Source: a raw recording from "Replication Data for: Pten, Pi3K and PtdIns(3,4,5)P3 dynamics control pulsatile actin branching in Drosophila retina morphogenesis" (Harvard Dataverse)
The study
The authors film living Drosophila retinas by confocal microscopy, mostly one projected stack a minute for about an hour, to study how Pten, Pi3K and the lipid PIP3 relate to actin and myosin as the tissue takes shape. Pi3K makes PIP3 and Pten removes it. Wild-type eyes are compared with several mutant and overexpression conditions.

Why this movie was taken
It is one of several recordings of myosin II in eyes mutant for the pten3 allele (EGUF method), to compare with wild-type eyes. The retina is seen face-on, probably pupal, exact age not recorded. Grey is Sqh::GFP, the myosin II regulatory light chain; this is inferred from the file name and pattern, as the archive note says Utrophin::GFP, apparently in error. An ommatidium normally has four cone cells inside two primary pigment cells, surrounded by lattice cells and bristles. There are 60 frames, 60 s apart (0 to 59 min), 0.119 µm per pixel, an excerpt (frames 74-133) of a longer acquisition. No stimulus is recorded. Stacks were z-aligned, smoothed, projected and probably drift-corrected (black margins). The eye is curved and the slab thin, so changes in visible area or brightness can reflect focus drift or bleaching.

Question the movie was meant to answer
How is myosin II distributed in a pten3 mutant retina, and does it change over about an hour?

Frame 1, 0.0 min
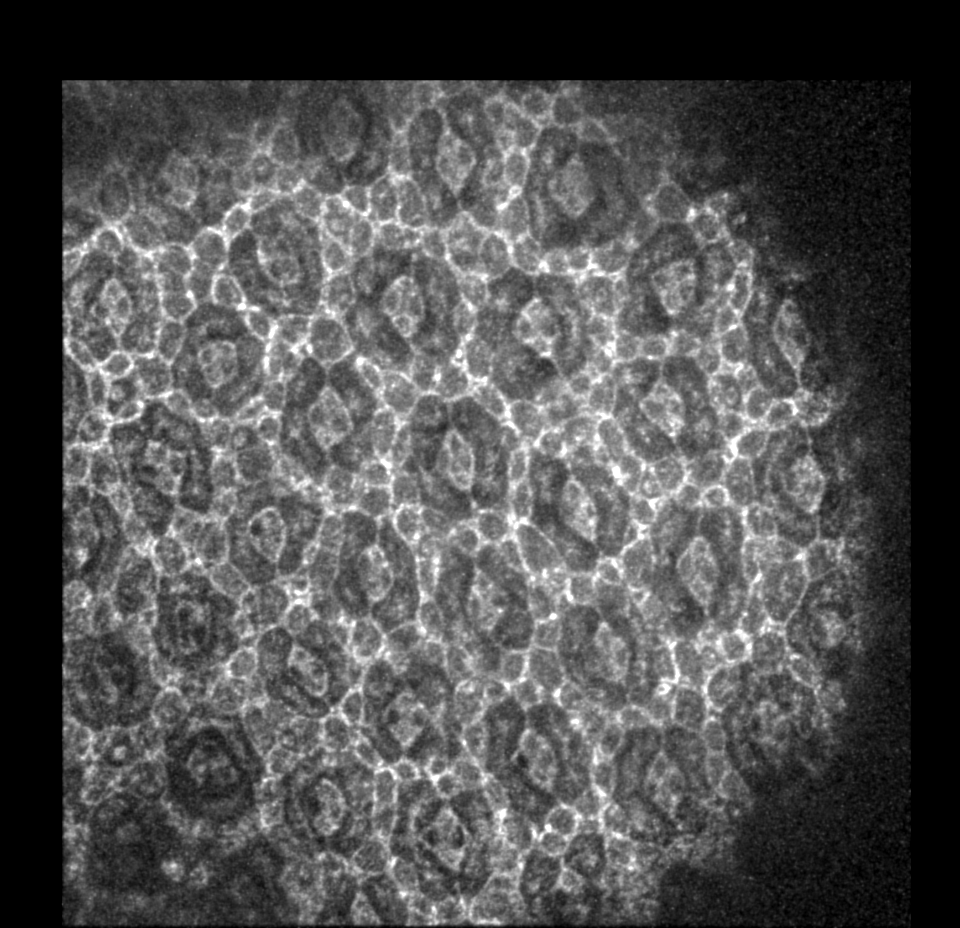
This is the pupal eye epithelium, in which each ommatidium sets four lens-secreting cone cells inside two primary pigment cells, and a lattice of smaller cells and bristles fills the space between units. In the wild type, surplus lattice cells are removed and the remainder narrow into a mostly single-file honeycomb. Contacts shorten when myosin II pulls on cortical actin, and lengthen when branched actin pushes the membrane out. PIP3, made by Pi3K and removed by Pten, probably biases that balance, so losing Pten should raise or prolong PIP3. The recording asks where myosin II then sits and whether it shifts within an hour.

At the start, the ommatidia are already assembled: primary cells wrap most cone groups. Sqh::GFP is strongest along lattice cell borders and where they meet the primary cells, with brighter spots at some junctions, suggesting contractile cortex concentrated there. Primary cells look dark inside, while cone cells carry moderate signal with fine outlines. Many lattice cells are rounded, uneven in size and clustered two or more abreast, so the lattice is not a neat single file. That could reflect the mutation or simply an early stage; one frame cannot decide. Dim units at the margins probably lie outside the slab on this curved eye.

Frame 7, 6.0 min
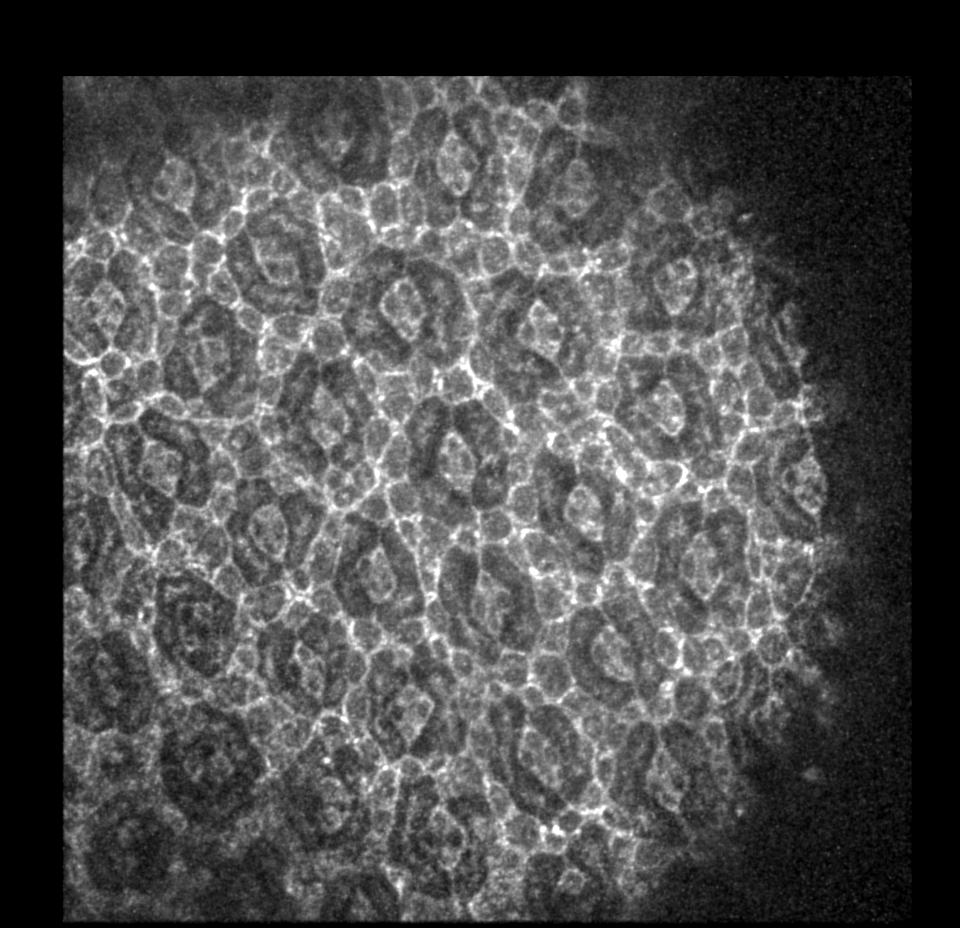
The lattice keeps its architecture while the myosin on its borders is redistributed on a scale of minutes. Cone groups stay enclosed by the same primary cells, and I see no lattice cell clearly lost and no neighbour exchange I can follow with confidence. Sqh::GFP instead strengthens and fades on individual contacts. Between two central ommatidia, a curved run of lattice borders becomes distinctly brighter from about 4 minutes and is still bright at 6, whereas a compact patch beside a neighbouring unit persists throughout. In other epithelia, such local changes reflect Rho-driven assembly and disassembly of myosin filaments, so these contacts are probably being pulled in turn rather than held under uniform tension. Whether the mutation alters that turnover cannot be told without wild type.

The ommatidia fading along the curved margin, where outlines become wavy and doubled, are probably slipping out of the imaged slab, so their change is not evidence of myosin loss.

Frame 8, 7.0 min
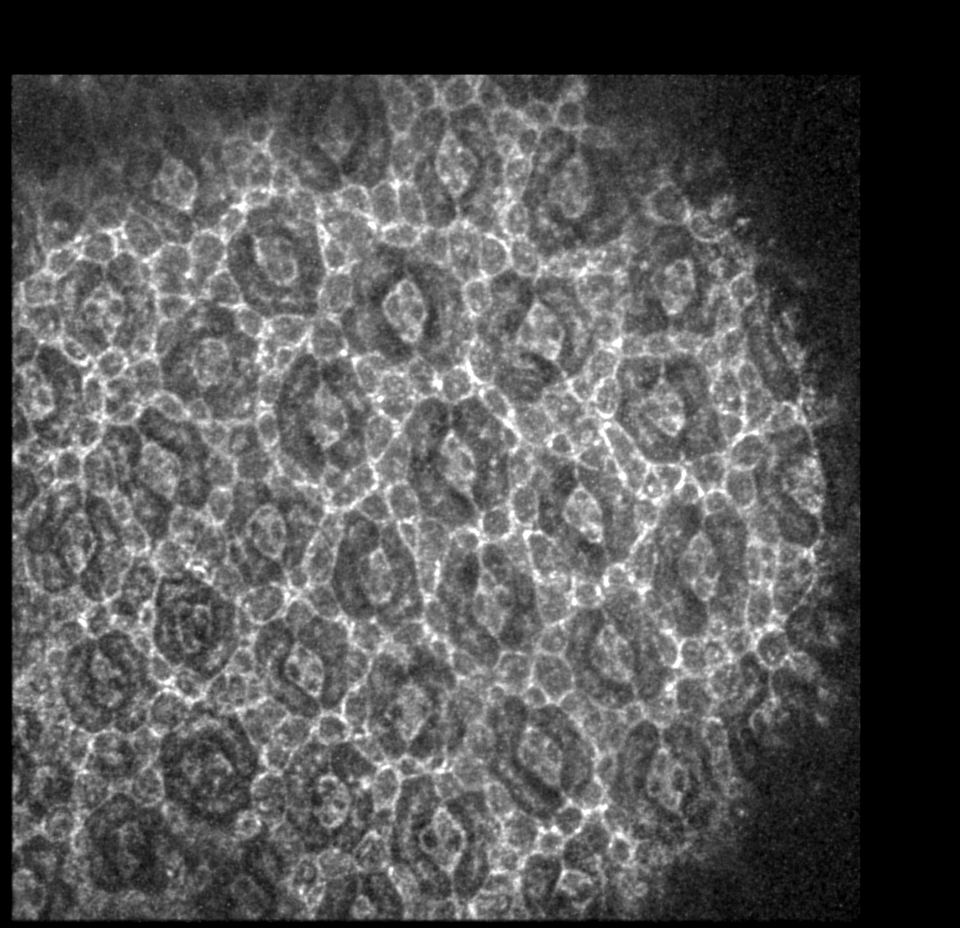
The retina keeps the same cell arrangement over this minute, and I see no lattice cell clearly lost and no neighbour exchange I can confirm. Most of the apparent change comes from a shift in the imaged field and probably its depth: more ommatidia enter along one side, and units near that side and the adjoining corner show clearer outlines together. Their brightening and altered cone-group shapes therefore don't show myosin recruitment or cell movement.

Across that shift, Sqh::GFP stays concentrated at a node where several lattice cells meet between ommatidia, suggesting a junction under sustained contractile load. The curved run noted earlier is still bright but looks less continuous, and a short, intense arc now sits where lattice cells border one dark primary-cell pair. The arc could be a burst of myosin filament assembly or simply cortex newly in focus. Only its persistence or fading over the next frames, at a steady depth, can help separate these.

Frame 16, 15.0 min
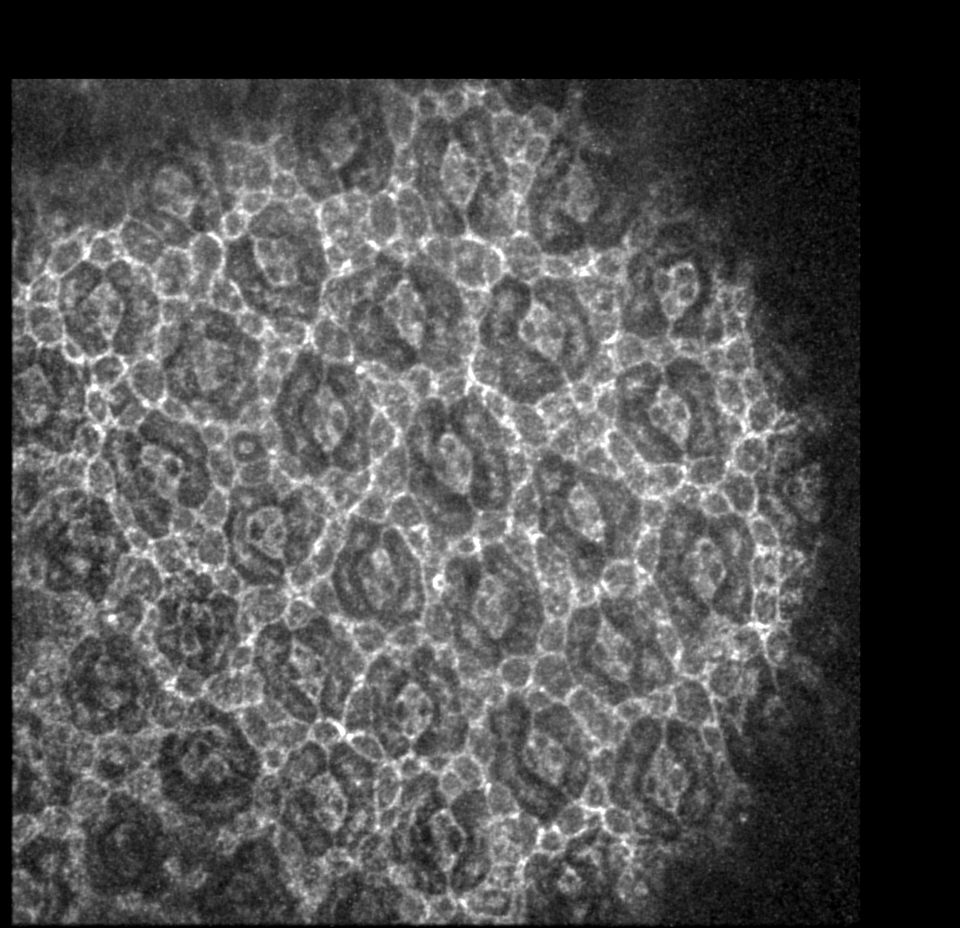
Myosin II keeps moving from contact to contact within a largely stable cell arrangement, and neighbouring borders rise and fall out of step. Between two adjacent central ommatidia, Sqh::GFP stays strong along one half of the border, peaking at about 12 minutes, while the other half weakens from about 13. Over the same stretch, lattice borders curving round one side of a nearby unit, strong at 7 to 8 minutes, weaken by 11 to 12 and only partly recover. A focus change would tend to shift such close contacts together, so local filament assembly and disassembly is the likelier cause, probably under Rho and Rho kinase.

The primary cells of those central units are still held apart by lattice cells. A rounded cell caps one end of the strip, an oval one lies at the other, and the cell between them is only faintly outlined, so the strip looks like a single line there. That middle cell may be squeezed apically or partly out of the slab; I can't confirm an exchange. The arc noted at 7 minutes has faded, so it wasn't a lasting cable.

A small ringed profile, probably a bristle group, sharpens from about 11 minutes, and units vanish at the eye's margin. Both fit changing depth.

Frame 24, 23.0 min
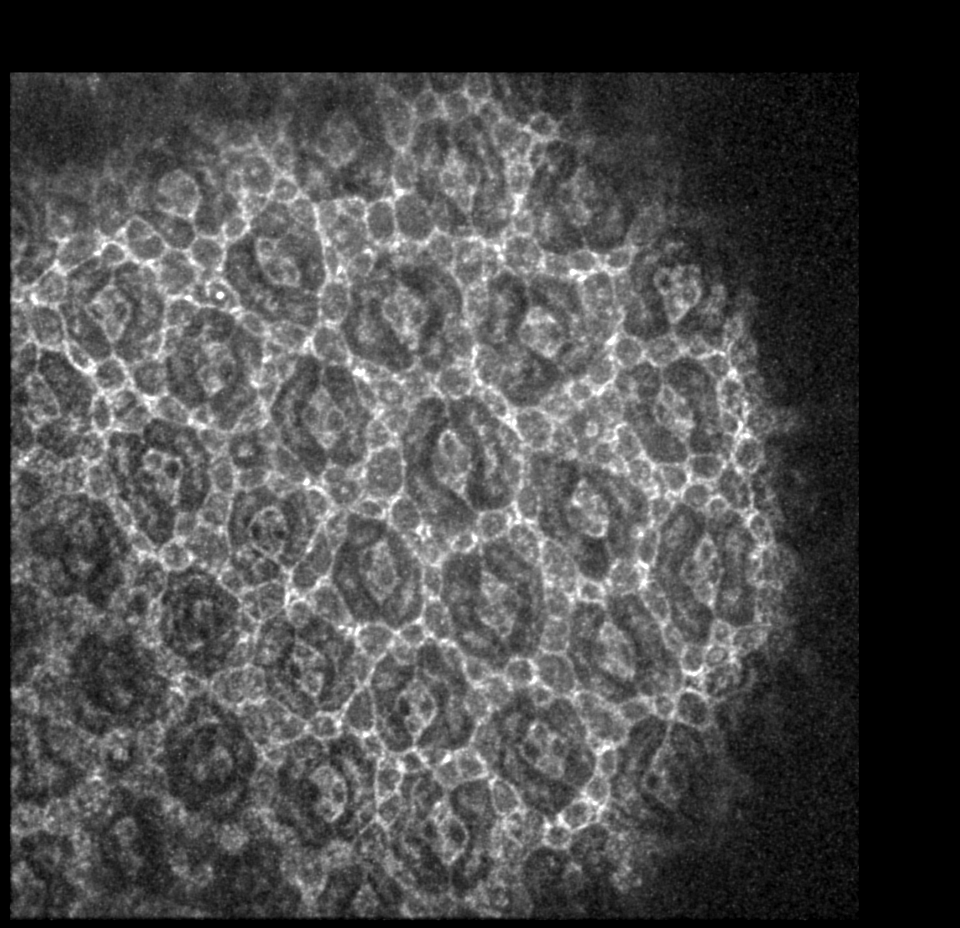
The lattice keeps most of its arrangement while its myosin fluctuates, with no progressive build-up at any set of borders. Around a lattice cell wedged between three ommatidia near the eye's margin, Sqh::GFP outlines the cell strongly at about 20 minutes and more weakly by 22 to 23, while nearby contacts change differently. That fits brief, local pulses of contraction rather than a lasting cable. In another lattice cell, Sqh::GFP gathers in a compact focus on the apical face, at 20 minutes and again from 22 to 23. Lattice cells of the pupal eye are known to pulse a medial-apical pool of actomyosin (PMC12848579), and this focus is probably one such pulse.

In the strip between the two central units, the middle lattice cell becomes visible again from about 16 to 18 minutes, lying to one side of the bright line. The line persists for these eight minutes, though its lower half looks less intense by the end. It has not visibly resolved into an exchange.

Small ringed profiles, probably bristle groups, are clear among the lattice cells, while cone outlines are lost in units on the opposite side and fade in one at the margin. This is probably shifting depth, so I would not read it as new bristles or lost myosin.

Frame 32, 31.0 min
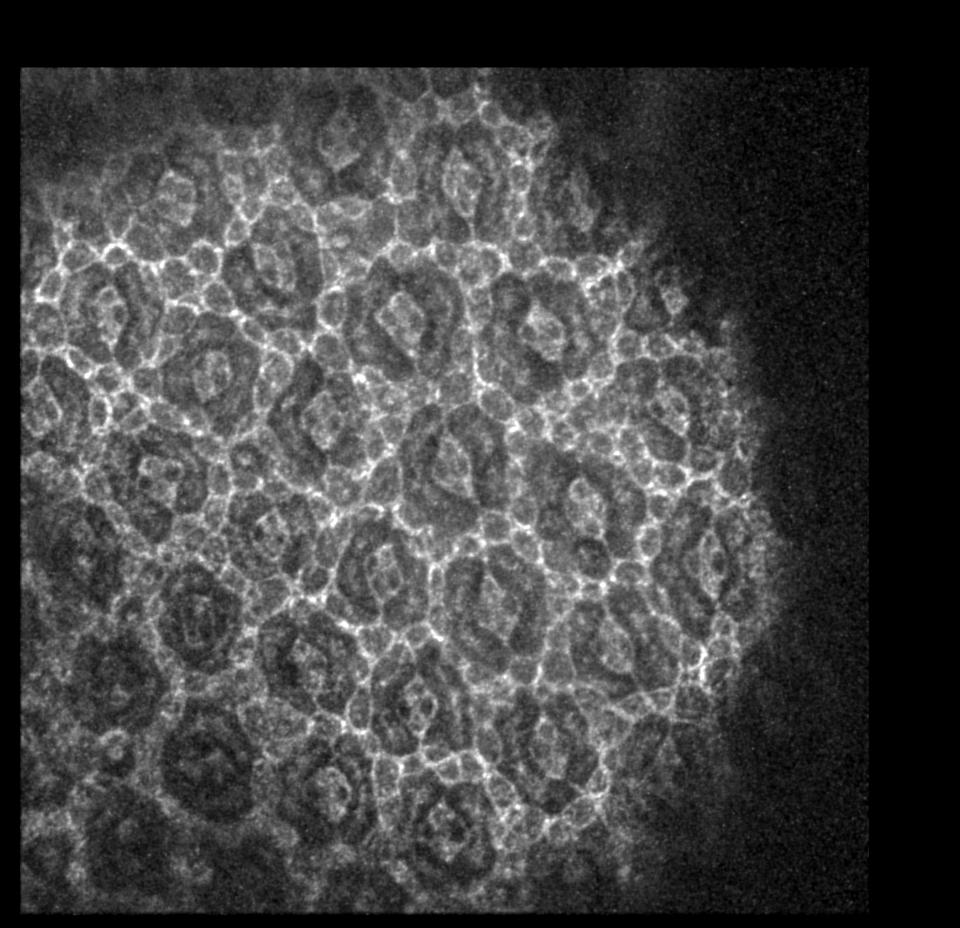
The lattice stays mechanically active while two of its cells settle closer together. In the strip between the central ommatidia, the middle lattice cell regains a clear outline by about 30 minutes. It has slid roughly 2 µm toward the oval cell since the start and now lies partly beside it rather than end to end. The bright line has become the contact between them. Its lower part, weakest at about 24 minutes, is bright again by 30 to 31, so the dip was a fluctuation rather than the start of relaxation. The cells may be drawn together by contraction or pushed by their neighbours; this marker cannot separate these, and a depth shift could exaggerate how clearly the middle cell shows.

Myosin changes elsewhere remain local. A lattice node between ommatidia beside the dimmer part of the eye stays strong through 31 minutes even as the surroundings fade, whereas a bright cluster on a contact nearer the centre is lost between about 25 and 28. The compact focus in another lattice cell stays near the middle of its apical face to about 25 minutes, lies close to the edge by 27 to 28, then fades, and the cell itself remains. That fits a medial myosin pulse ending without the cell leaving the epithelium.

Toward the dim side, cone outlines blur as primary cells stay dark and rounded, probably because of shifting depth rather than cell loss.

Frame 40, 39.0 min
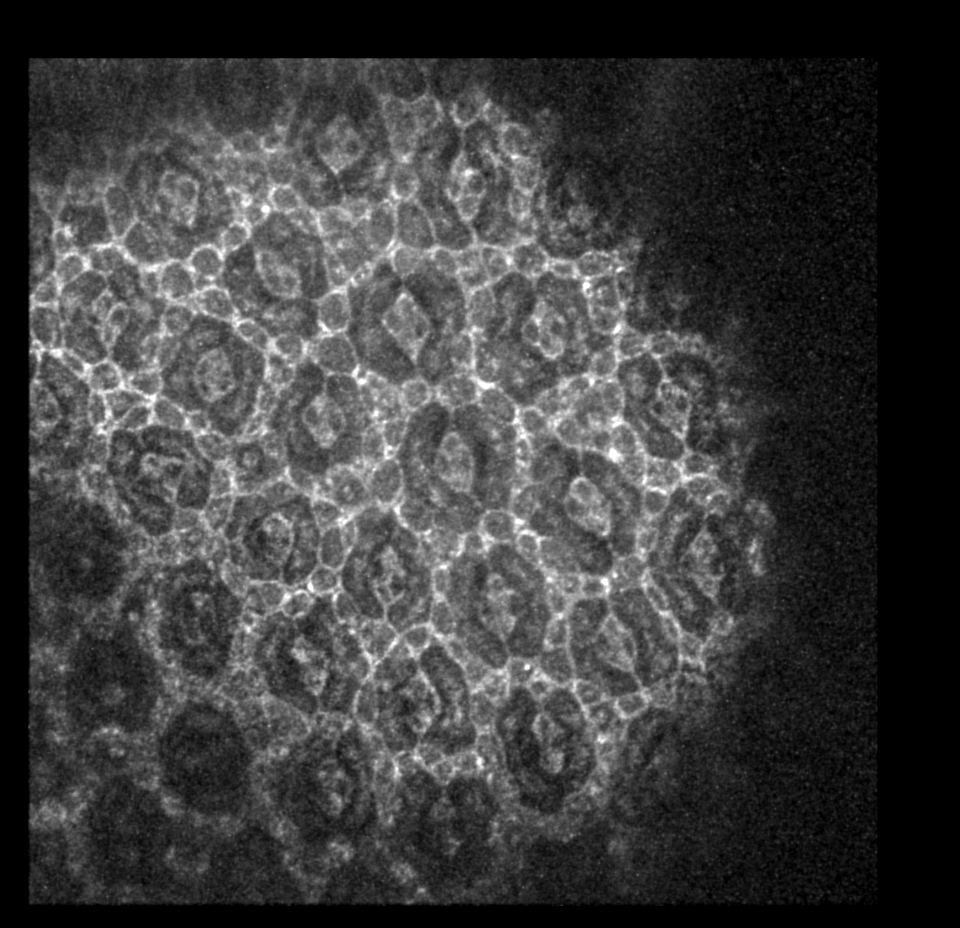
Myosin varies at individual lattice contacts while the two central lattice cells stay side by side. Their shared border, the line between the central units, is at its brightest around 33 to 34 minutes, about twice the local mean, and drops by 38 to 39, again without resolving into an exchange. The pair therefore keeps its arrangement while the load on its contact rises and falls.

Near the lower margin, a rounded lattice cell between two ommatidia carries a compact Sqh::GFP spot at its edge at 32 to 35 minutes. The spot is weaker around 36 to 38, and at 39 a point-like focus lies inside the cell's outline rather than on its border. A contact at the next corner stays bright throughout these minutes. The two do not rise and fall together, so short-lived filament clusters at the junction and on the apical face probably contribute, though at one frame a minute I can't exclude brief focus changes or one-frame noise.

Along the lower margin, lattice outlines clear at 34 to 35 minutes become diffuse by 38 to 39, and an adjoining unit loses its cone outlines. Whole units fade together with their borders, so this is probably the curved eye leaving the slab, not myosin loss.

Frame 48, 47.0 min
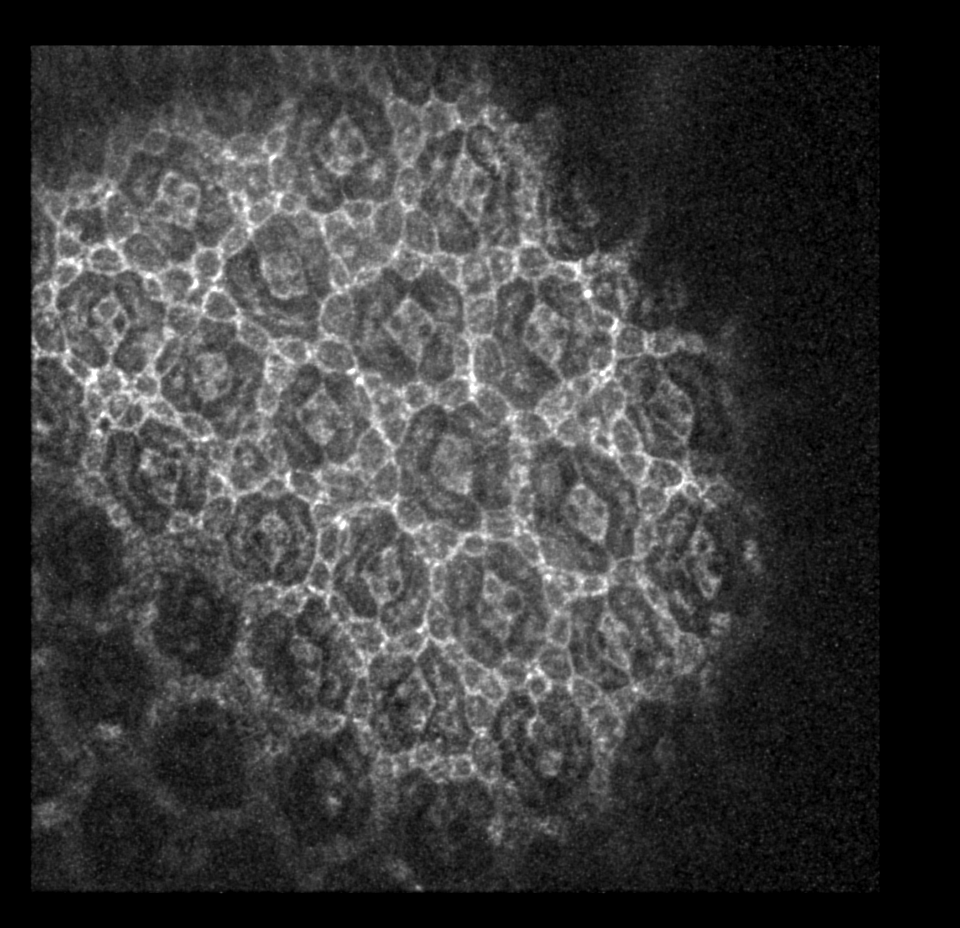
Myosin II is loading some lattice contacts again. The border between the two central ommatidia, dim at 39 minutes, regains Sqh::GFP by about 41 to 44 and is still strong at 47. Both cells flanking it are now well outlined: a narrow lattice cell on one side and the oval one on the other. The narrow cell has moved about 3 µm along the strip since the start while the oval has stayed roughly in place, so cells that began end to end now share a contact of about 2 µm or more. The oval's contact with the opposite primary cell has shortened. This is a local rearrangement that has not completed a neighbour exchange, and myosin on the growing contact shows that loading alone does not make it shrink.

Beside a neighbouring unit, a broken border becomes a straighter, more continuous line from about 43 to 47 minutes. Straightening with myosin gain suggests rising tension, but I see no clear shortening, so the pull is probably still being resisted.

The point-like focus near the lower margin is gone by 40 minutes, but compact spots return at that cell's edge at 43 and 45 and near its corner at 47, so clusters recur there. The dim side loses cone outlines and lattice detail together, again more consistent with the curved eye leaving the slab.

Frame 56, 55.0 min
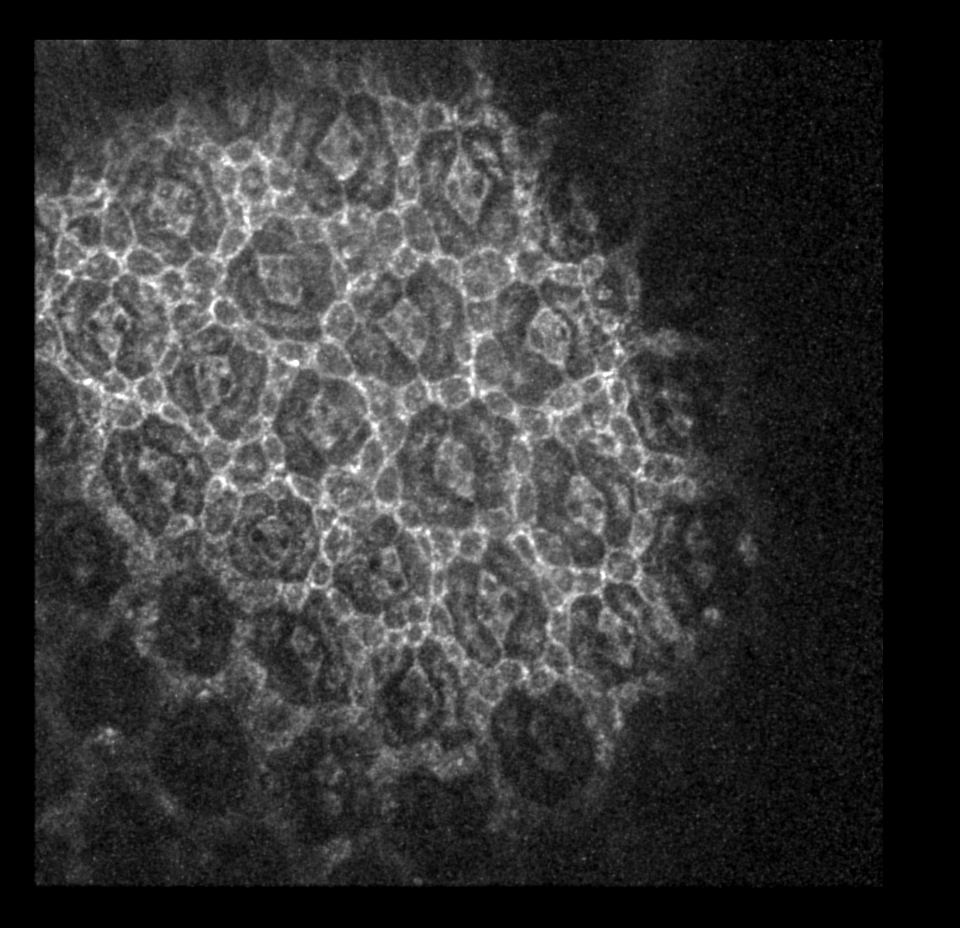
Lattice cells around one ommatidium near the lower margin seem to relax or re-expand at their apical ends while myosin on their borders reorganizes. At 47 minutes, Sqh::GFP forms a nearly continuous arch over that unit's primary cells. From about 51 minutes the arch breaks into segments around a rounder lattice profile, and at the next corner another rounded profile becomes strongly outlined by 54 to 55. Lower tension along the arch, with actin-driven re-expansion, could explain this, though a small depth change could also reveal wider profiles. I see no neighbour exchange there.

Below the same unit, Sqh::GFP concentrates on the contact between two small lattice cells, at the corner where spots had come and gone earlier. It is intense from about 49 to 53 minutes, weaker at 54 and not distinct at 55. Its persistence over several frames fits a transient myosin cluster better than noise.

The line between the two central units stays bright, apart from a dip at about 53 minutes in its lower half, and the two lattice cells beside it keep their side-by-side arrangement. Loading there outlasts the cluster.

Units at the lower and outer margins lose cone and lattice outlines together, probably as they leave the slab.

